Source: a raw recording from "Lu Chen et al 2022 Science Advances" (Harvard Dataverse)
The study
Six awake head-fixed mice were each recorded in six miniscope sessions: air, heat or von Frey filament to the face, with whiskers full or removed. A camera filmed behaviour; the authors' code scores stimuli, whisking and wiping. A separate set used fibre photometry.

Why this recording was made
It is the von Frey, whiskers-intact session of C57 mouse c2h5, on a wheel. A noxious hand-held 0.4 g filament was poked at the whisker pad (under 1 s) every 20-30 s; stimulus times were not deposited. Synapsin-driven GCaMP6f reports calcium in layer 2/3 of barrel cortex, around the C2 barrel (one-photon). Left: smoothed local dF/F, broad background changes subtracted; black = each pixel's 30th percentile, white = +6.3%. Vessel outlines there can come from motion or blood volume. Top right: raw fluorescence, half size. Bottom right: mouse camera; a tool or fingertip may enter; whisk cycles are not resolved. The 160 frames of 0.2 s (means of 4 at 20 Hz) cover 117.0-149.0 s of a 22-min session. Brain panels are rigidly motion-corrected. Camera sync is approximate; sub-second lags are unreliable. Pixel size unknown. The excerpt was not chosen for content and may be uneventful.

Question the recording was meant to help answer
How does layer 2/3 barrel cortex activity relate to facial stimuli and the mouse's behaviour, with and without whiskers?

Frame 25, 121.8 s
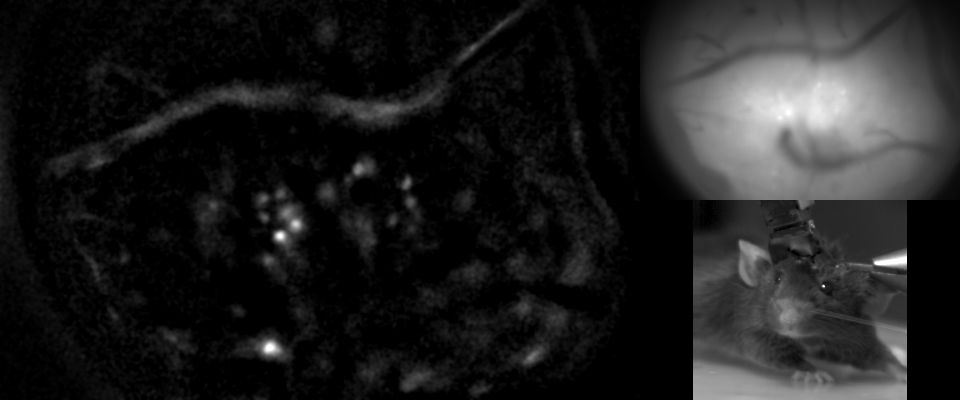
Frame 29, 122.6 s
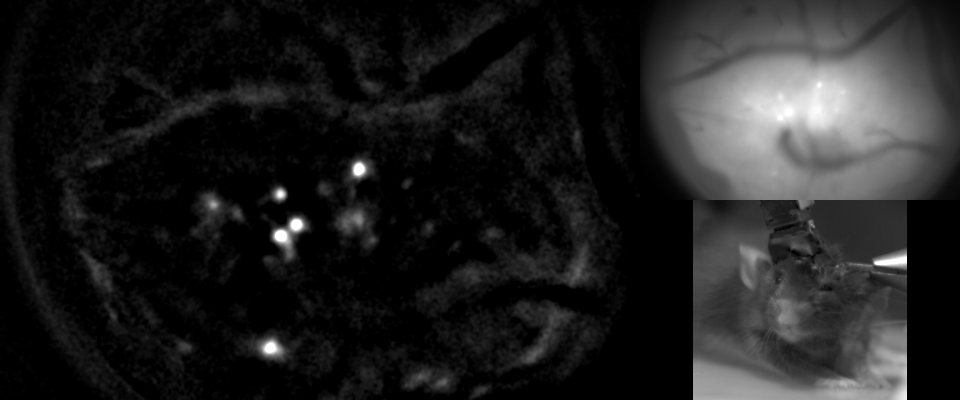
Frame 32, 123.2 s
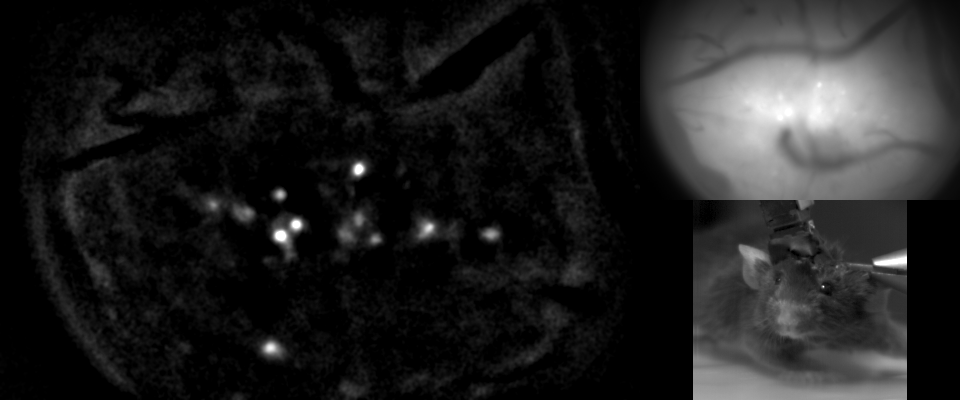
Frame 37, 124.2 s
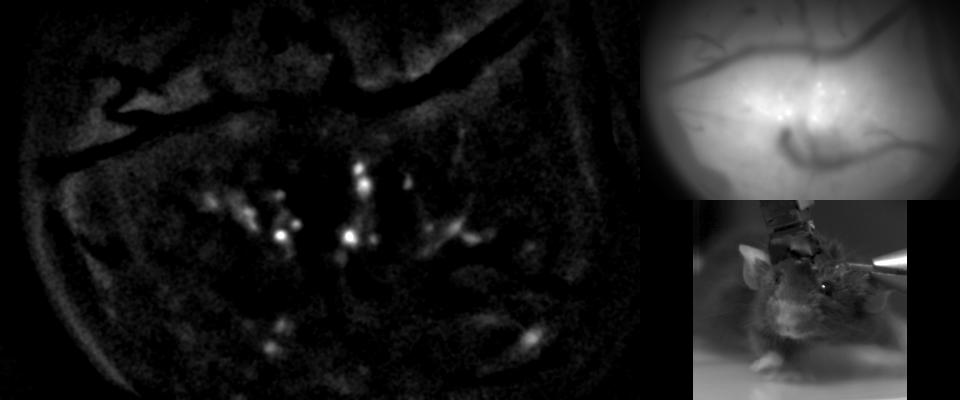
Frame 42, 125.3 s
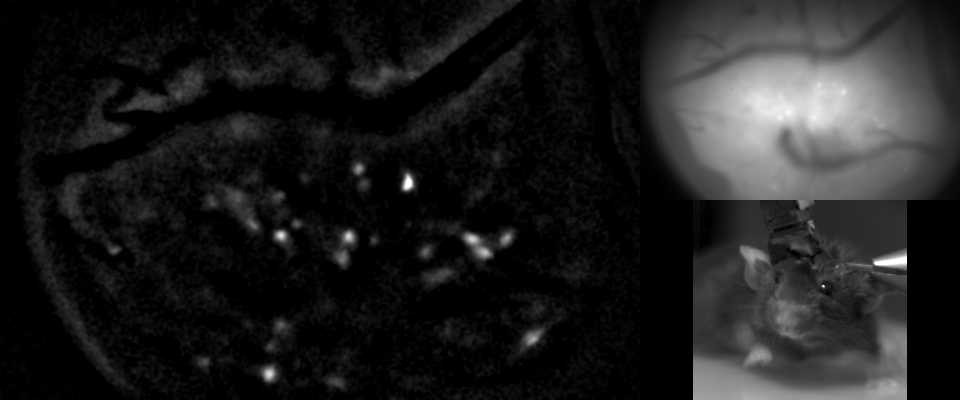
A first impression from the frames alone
The same two neurons (and a faint third spot) fire together about 1.6-1.8 s after each poke. Seen: the mid-field neuron and the later recruit of the large-vessel pair are both bright at 124.0-124.2 s, after bending at 122.4 s, and again at 143.4 s, after bending at 141.6-141.8 s. They occupy the same positions both times, with the same faint small spot beside the mid-field cell. A hazy column joins the two cells at 124.2 s and is present at 142.6 s, just before both brighten at 142.8 s. The later recruit also fires alone at 129.1 and 135.9 s, but the mid-field neuron is strong only in these two post-poke periods. Running onset without contact (138.5-139.1 s) does not strongly recruit it. The notes described each event but did not link them. Inference: this could be a delayed post-poke ensemble (pain-related, reaction or arousal), with the haze as shared neuropil or out-of-focus dendrites. Two repeats, both during vigorous movement, could be coincidence.

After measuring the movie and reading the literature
Two brain cells after two pokes: probably chance
In one mouse the same two brain cells lit up about a second after each of two face pokes, but two repeats among 76 active spots are no more than chance gives, and a second recording of that mouse did not show the pair again.

The tests that could have supported a poke-linked pair did not, and the decisive one, all pokes over the 22-min session, could not be run. 

In this 32 s excerpt the filament was strongly bent at 122.4 and 141.8 s. After both pokes a mid-field cell and a cell beside the large vessel brightened in unchanged positions, with a weak third spot and a haze. The two cells are real transients: they survive local background subtraction in raw fluorescence, and residual motion is below a pixel. Smoothing, motion correction or frame averaging therefore did not make them. The display's black level hides small rises, so 'only after pokes' holds for large events only. The excerpt's two pokes make chance repeats easy.

The quoted 1.6-1.8 s is the mid-field cell's peak; its half-rise is about 1.0 s after bending. The other cell follows by about 0.5 s once and coincides once. Two of its four onsets have no poke. The third spot starts during first contact, and the haze also appears without bending. This is not a fixed triplet.

Of 76 active regions, two responded 0.4-1.8 s after both pokes; shifted pokes give 0.86 (p=0.19), and shifting every region independently gives the same answer (p=0.21). One qualifying pair was seen against 0.35 expected (p=0.19). Had these two cells been named beforehand, their double coincidence would have p=0.057; they were not.

In the same mouse with whiskers trimmed, vessels place the mid-field cell at a matching spot (r about 0.9). It rises four times, once in the window, and most strongly without a poke. On the other side, that one response has a similar lag, so the cell answered three of four pokes in all. Its partner cannot be matched securely. Two other mice with checked poke times gave 2 of 130 and 3 of 165 regions, within chance, although one had an excess of post-poke onsets overall (31 against 17, p=0.01).

I favour coincidence in a shared moving, post-touch state (about 65%), then an unreliable late response of one cell (about 25%); a specific pain ensemble is about 4%. The cause was not tested, and nothing extends beyond these cells.

The nearest paper opened, PMC9243138, reports deep barrel-cortex responses peaking at filament bending; PMC6565743 reports seconds-long running-related activity in a third of layer 2/3 cells. Nothing new is established beyond a lead about one cell. The source paper could not be opened.

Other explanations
1. A alone has a real, unreliable late response to the poke, its withdrawal or the following movement; B is coincidental. For: 3 of 4 pokes over two sessions, similar lag. Against: 3 of 4 trimmed rises fall outside the window. About 25%.
2. Specific A+B(+C) delayed pain ensemble. For: 2 of 2 pokes here. Against: 2 of 4 B onsets are poke-free, C starts early in event 1, chance-level counts, no repeat in the trimmed clip. About 4%.
3. Pure movement cell. For: vigorous movement after both pokes. Against: A has no large event at the poke-free movement onset at 137.7-139 s. About 4%.
4. Image artefact. Against for A and B: compact, in raw data, no more than 0.5 half-size px residual shift, no duplicate frames. Scattered light or neuropil may contribute to C (r=0.81 with A) and to the haze, which coincides with a raw background rise around all five regions examined. About 2% for A and B.

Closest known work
Nearest opened: PMC9243138 (passages). Noxious heat and a 10 g von Frey filament on the whisker pad drive mouse barrel-field and dysgranular neurons; barrel-field L5b multiunit activity peaks when the filament bends. Same: stimulus type and area. Differs: electrophysiology, 10 g rather than 0.4 g, deep layers, no late pair.
PMC6565743 (passages): 32% of L2/3 barrel neurons rise at running onset and stay up for seconds; L2/3 touch responses are sustained. Same: calcium imaging, running mice. Differs: wall touch, not noxious.
PMC6370338 (passages): L2/3 is sparse; POm input gives delayed depolarisation up to 1 s in rats. A possible mechanism, untested here.
PMC10209111 (search abstract only, not opened): S1 L5/L6 and nociceptive behaviour.
Left as new: nothing established; only the untested lead that cell A responds late.

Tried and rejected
'Not real' under novelty refers to the poke-linked pairing, not to the calcium transients, which are real. 
Display filtering or jumps as the source of A and B: rejected. 
Poke-locked count above chance: not found at seven settings (p=0.06-0.19), nor in the pair and independent-shift tests. It depends on poke time: moving both pokes by -0.6 to +0.6 s gives 3, 3, 2, 2, 2, 1, 0 regions. 
First onset list was looser and was replaced. Global alignment of the two c2h5 sessions was weak (0.38-0.52); local alignment is good for A, but B is ambiguous (9 px off), so the pair itself was not securely tested there. 
Against a pure-chance view elsewhere: c2h4_vf_full has more onsets after pokes than expected (31 against 17.0, p=0.01) and 2 exclusive regions (p=0.03), uncorrected for several tests. Poke-evoked activity or movement could explain these; they are other cells in another mouse. Its poke times were then checked by eye and hold, as do those of c2h6. 
The detector finds A and B, but two pokes per clip give little power.

